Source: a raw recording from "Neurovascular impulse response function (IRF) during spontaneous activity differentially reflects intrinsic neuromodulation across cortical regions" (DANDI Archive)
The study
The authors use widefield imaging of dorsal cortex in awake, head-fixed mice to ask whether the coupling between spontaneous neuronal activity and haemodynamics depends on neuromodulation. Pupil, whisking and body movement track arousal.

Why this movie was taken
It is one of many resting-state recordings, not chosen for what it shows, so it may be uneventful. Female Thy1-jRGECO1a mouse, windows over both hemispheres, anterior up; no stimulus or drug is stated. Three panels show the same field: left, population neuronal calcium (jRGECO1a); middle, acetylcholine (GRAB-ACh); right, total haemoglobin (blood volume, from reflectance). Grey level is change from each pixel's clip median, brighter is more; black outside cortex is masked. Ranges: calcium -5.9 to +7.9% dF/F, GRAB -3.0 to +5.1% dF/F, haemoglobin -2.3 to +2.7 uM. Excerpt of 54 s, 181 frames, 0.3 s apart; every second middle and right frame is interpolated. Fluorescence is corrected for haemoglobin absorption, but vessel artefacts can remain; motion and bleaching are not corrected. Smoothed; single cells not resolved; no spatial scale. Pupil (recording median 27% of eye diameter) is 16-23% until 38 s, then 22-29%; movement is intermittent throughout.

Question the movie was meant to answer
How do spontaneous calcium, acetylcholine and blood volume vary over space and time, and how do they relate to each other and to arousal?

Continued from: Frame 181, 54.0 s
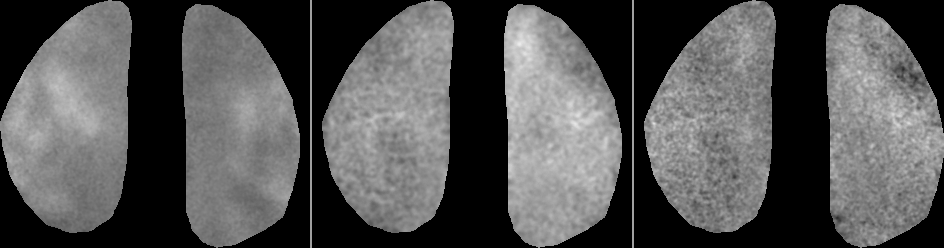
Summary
Linked pyramidal networks produce bursts and regional silences, the basal forebrain supplies acetylcholine in broader pulses, and vessels respond later. From 0 to 12 s, lateral sensory and anteromedial motor cortex fired, fell quiet and fired together again on both sides. Sensorimotor neurons then went silent about every 2 to 7 s (for example near 5.4, 7.8, 14.4, 24.6, 28.2, 30.9, 35.4, 40.5 and 49.8 s), usually sparing other areas, probably as regional down states; at 24.6 and 40.5 s posterior cortex was silenced too. Recovery often took under a second and was roughly mirrored, probably through callosal or thalamic links, although lateral bursts could be one-sided (14.4 s) or alternate (35–37 s).

Blood volume rose over several bursts 0.6–1.2 s later (10.2, 13.2, 20.4, 34.2, 39.6, 43.2 and 53.4 s), as expected if active neurons dilate nearby arterioles. Acetylcholine rose broadly near 3, 13, 15.6, 20, 27, 33.6, 38–39, 43.8, 48 and 53–54 s, and most rises fell within a second or two. The 38–39 s rise, with the largest calcium burst, came with whisking, body movement and pupil dilation; the deep silence at 40.5 s came once movement stopped.

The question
Largely, for space and time. Calcium varies fastest and most locally: a cortex-wide component holds about half its variance, against about 60% for blood volume and 84% for acetylcholine. Blood volume is best matched to local calcium 0.6–1.2 s earlier (mean correlation about 0.5). That coupling is clearest at 13.2, 33.6–34.8, 38.4–39.6 and 42.0–43.2 s, unequal between hemispheres, and absent after some firing (the posterior patches at 44.4 s). Acetylcholine rises with calcium or within about 0.6 s of it, but strong firing also occurs while it is low (12.0, 52.2 s), so a surge is not required. In two-second averages, calcium and acetylcholine follow body movement (correlations about 0.64 and 0.55) and whisking (about 0.58 each); acetylcholine also follows the pupil (0.52), and blood volume follows none clearly. Movement-linked arousal is thus part of the answer, though one clip cannot show cause. Acetylcholine and blood volume are sampled only every 0.6 s, fine acetylcholine patterns resemble blood volume (43.2 s), and brain motion is not excluded; whether acetylcholine changes coupling is untestable here.

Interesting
1. Lateral and anteromedial cortex co-activate on both sides (0, 12.0, 42.3–42.6 and 52.2 s), peaking in the same frame, so no sensory-to-motor order is visible. They also co-vary in another recording of this mouse. The 0 and 12.0 s events arose in bins with little whisking or movement, which favours shared drive or network rebound over whisking. I am fairly sure of the pattern, unsure of the cause. Align bursts to whisker video at higher frame rate, then silence whisker cortex or thalamus optogenetically.

2. Veins near the midline lose haemoglobin on both sides as acetylcholine rises (3.0, 13.2, 27.0, 37.8 and 43.8 s). They have no bright flank, and draining veins lose blood early when mice start to run [PMC11931294], so intracranial pressure or venous constriction at movement may empty them. Vertical brain motion is the main alternative. I am sure of the pattern, moderately of the cause. Image vein diameter and brain position with two-photon microscopy during twitches.

3. Acetylcholine is always larger in the anteromedial cortex of the same hemisphere, by about 1.4 times, in every rise here and in another recording of this mouse, without matching calcium. So constant a ratio suggests uneven sensor expression, optics or a fixed regional bias, rather than release that differs between events. I am fairly sure of this. Map sensor expression, image a ligand-insensitive GRAB mutant, and record calcium in cholinergic axons.

